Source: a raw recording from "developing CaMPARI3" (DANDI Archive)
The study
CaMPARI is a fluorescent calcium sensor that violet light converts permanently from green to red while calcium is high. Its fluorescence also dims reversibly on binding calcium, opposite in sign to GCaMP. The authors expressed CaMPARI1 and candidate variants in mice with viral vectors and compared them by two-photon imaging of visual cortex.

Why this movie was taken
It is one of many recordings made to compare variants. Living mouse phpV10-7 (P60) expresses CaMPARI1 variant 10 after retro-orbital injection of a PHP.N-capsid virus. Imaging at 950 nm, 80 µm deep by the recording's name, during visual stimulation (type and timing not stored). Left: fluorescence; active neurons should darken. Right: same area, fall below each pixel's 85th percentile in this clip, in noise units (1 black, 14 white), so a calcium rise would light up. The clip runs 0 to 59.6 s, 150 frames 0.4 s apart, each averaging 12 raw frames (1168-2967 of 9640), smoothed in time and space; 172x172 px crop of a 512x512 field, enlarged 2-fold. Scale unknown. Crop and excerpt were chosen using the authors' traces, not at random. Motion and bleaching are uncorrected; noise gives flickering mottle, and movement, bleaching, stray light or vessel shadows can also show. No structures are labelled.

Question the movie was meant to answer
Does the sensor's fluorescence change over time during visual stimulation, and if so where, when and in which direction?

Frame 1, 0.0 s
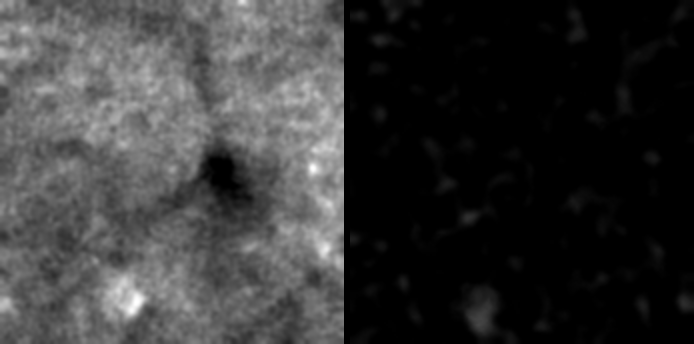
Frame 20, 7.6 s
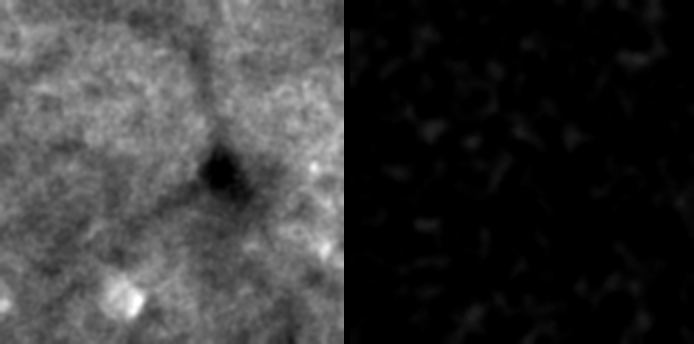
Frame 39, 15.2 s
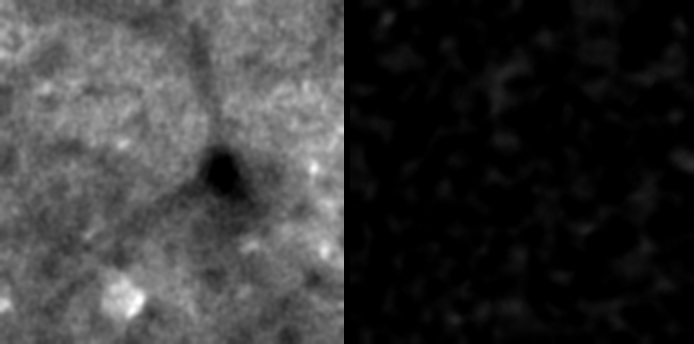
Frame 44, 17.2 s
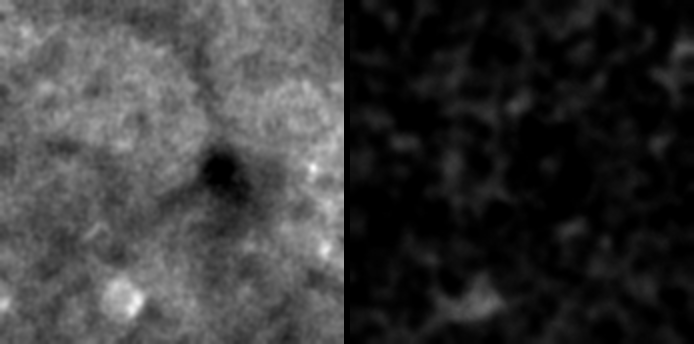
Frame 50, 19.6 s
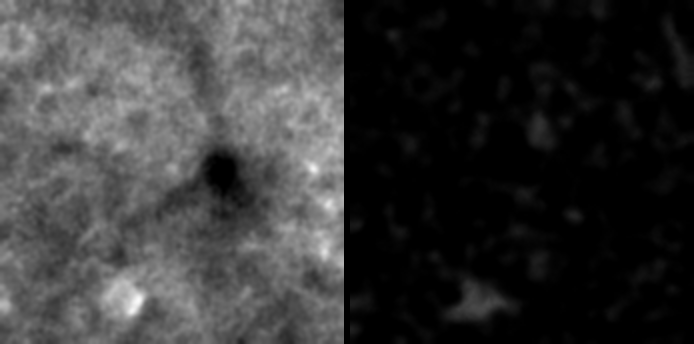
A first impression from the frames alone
The soma's dimmings recur about every 8 s, with graded size that peaks at 24 s. The notes treated the dips as separate episodes, but put in order they look roughly periodic. The soma is low at about 0-1, 8-10, 17-19, 24, 32-35, 40.8, weakly 48.8 and 56-57 s. Depths are roughly 5, 4, 8, 17, 12, 7, 3 and 8%, so they rise to one maximum and mostly fall away. A regularly repeated visual stimulus whose direction or orientation changes each time would give this in a tuned neuron. It would also make several dips rejected as ambiguous (8-10, 40.8, 56-57 s) weak off-preference responses. Inference from the stated averaging: 12 raw frames per 0.4 s makes 8 s about 240 raw frames, and 9640 raw frames is close to 40 such periods. That fits a regular trial design but does not prove one. Caveats: there are only about eight cycles, an extra dip occurs at 38.0 s, the 48.8 s trough is hardly specific to the soma, the third episode is broad, and slow spontaneous or arousal rhythms could look similar.

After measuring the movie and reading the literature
Neuron dims in step with an 8-second stimulus cycle
One mouse visual-cortex neuron, and more weakly the tissue around it, dims roughly every 8 seconds, probably because a visual stimulus repeated every 8 seconds (an 8-second cycle is clear in 3 of 5 other recordings); whether its unequal dips mean it prefers one direction cannot be told from this clip.

Three things stand against a strong claim. No stimulus log or full recording was available, a free period search in this clip is not significant, and a common trial clock over all six movies is not significant (p 0.15).

The bright soma does dim repeatedly: 6 of the reader's 8 dips are found automatically, deepest (17.5%) at 24 s. Neuropil falls by a few percent in 5 of those 6, so the events are not private to the cell. Lateral shift is at most 0.15 px.

Is it an 8-s rhythm? Dip spacing is as irregular as red noise and the autocorrelation has no 8-s peak. A sinusoid fixed at 8 s fits the soma better than red noise (p 0.001-0.006), also without the 24-s event, but less so with plain linear detrending (p 0.017-0.039).

The other movies add the main support. Three of five, from three other mice, show whole-field cycles of 7.9-8.0 s; one is borderline and one shows none. Counted from raw frame 1, two of the three darken at 4-5 s of each cycle, and the third brightens in that half, in a way that suggests monitor light. In the main clip the mean soma change in the corresponding window is negative in 6 of 7 trials, though an onset one second later fits as well. The soma lags the field response of the two other mice and fails a test at their phase. Of 10 soma-like bright ROIs in other movies, 4 show a ring-corrected 8-s cycle (uncorrected), 3 in the same half-cycle.

The likely schedule is published: PMC9871923 imaged CaMPARI1 at 950 nm and 30 frames/s with 4-s gratings in 8 directions, 4 or 8 s grey, 5 repeats. At 4+4 s that is 9600 frames, against 9640 here. This is inference; the record gives no timing.

Seen: recurring dimming in one soma and its surroundings. Untested: that the stimulus, calcium or tuning causes it. Field dimming could include stimulus-locked blood-volume change. The grading is the weakest part: each direction would occur once, and soma and ring depths covary over 7 trials (r=0.91, or 0.63 without the 24-s trial), so shared gain or state explains it at least as well as tuning.

Averaging and light smoothing cannot make an 8-s cycle. The excerpt was chosen for its clearest dip, so the 24-s peak, and the impression of a rise and fall around it, are partly selected.

The reader's guess of a regular trial is probably right; the tuned-neuron part is undecided. Stimulus-locked CaMPARI decreases in V1 are already reported (PMC9871923, PMC6202339), as are neuropil grating responses (PMC5519560). The deciding test is folding all 40 trials of the full recording by direction.

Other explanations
1. Grading from trial gain, brain state or spontaneous events rather than tuning: depths of soma and ring covary over 7 trials (r=0.91; 0.63 without the 24-s trial); one repeat per direction; broad 30-36 s episode. About 0.6 for the grading.
2. Neuropil contamination as the whole soma cycle: shared timing, and the ring-regressed 8-s part is only p 0.03-0.04. Against: soma fractional changes 2.25 times larger. About 0.12.
3. Slow spontaneous or arousal rhythm: cannot be excluded in this clip (free search not significant, all-movie clock p 0.15). Against: 7.9-8.0 s in 3 of 5 movies from three other mice. About 0.08.
4. Stimulus-locked blood-volume change: would also dim the field at 8 s and scale with brightness; untested. May explain part of the ring's 2%; about 0.15 as main cause of the ring cycle, 0.05 for the soma's 17% dip.
5. Monitor light: likely in rec_15978685 (brightening, amplitude nearly independent of brightness, 2.5-3.2 units). In the main clip the brightness dependence argues against it; about 0.03.
6. Motion or focus: lateral shift at most 0.15 px; depth movement not measurable. About 0.05.
7. Chance periodicity in this soma: about 0.1.

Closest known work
Nearest: PMC9871923 (opened, passages), CaMPARI1 against CaMPARI2 in mouse V1. Same: 950 nm, 30 frames/s, fluorescence decreases to gratings, 8 directions, 4 s grating with 4 or 8 s grey, 5 repeats, tuned and oriented cells, example traces per its Fig. 4 caption. Differs: local injection, sensor versions, known stimulus, anaesthetised.
PMC6202339 (opened, passages): CaMPARI2, 950 nm, 8 directions, 4 s grating + 8 s blank, example cells in Fig. 4b. Differs: 12-s cycle, which does not match here.
PMC5519560 (opened, passages): mouse V1 neuropil responds to gratings strongly and more reliably than nearby somata. Differs: OGB and GCaMP6s, which brighten.
Left as new: only variant 10 and systemic delivery as another example of an expected response.

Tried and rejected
Dip-interval regularity as proof of rhythm: no better than red noise. Autocorrelation peak at 8 s: absent. Free period search in the clip: not significant. One clock over all 6 movies: p 0.15. Fixed phase from two other mice: ring p about 0.05-0.07, soma p about 0.48. A lowest-quartile response measure is biased downward, so it was replaced by the window mean. A 12-s cycle as in PMC6202339: not matched. Amplitude repeat every 8 trials: not testable. Saturation: about 1% of soma-area pixels, negligible. Smoothing of 0.4 s and 12-frame averaging cannot make an 8-s cycle; high-pass filtering can favour one, so nulls were filtered alike and p values weaken without it.

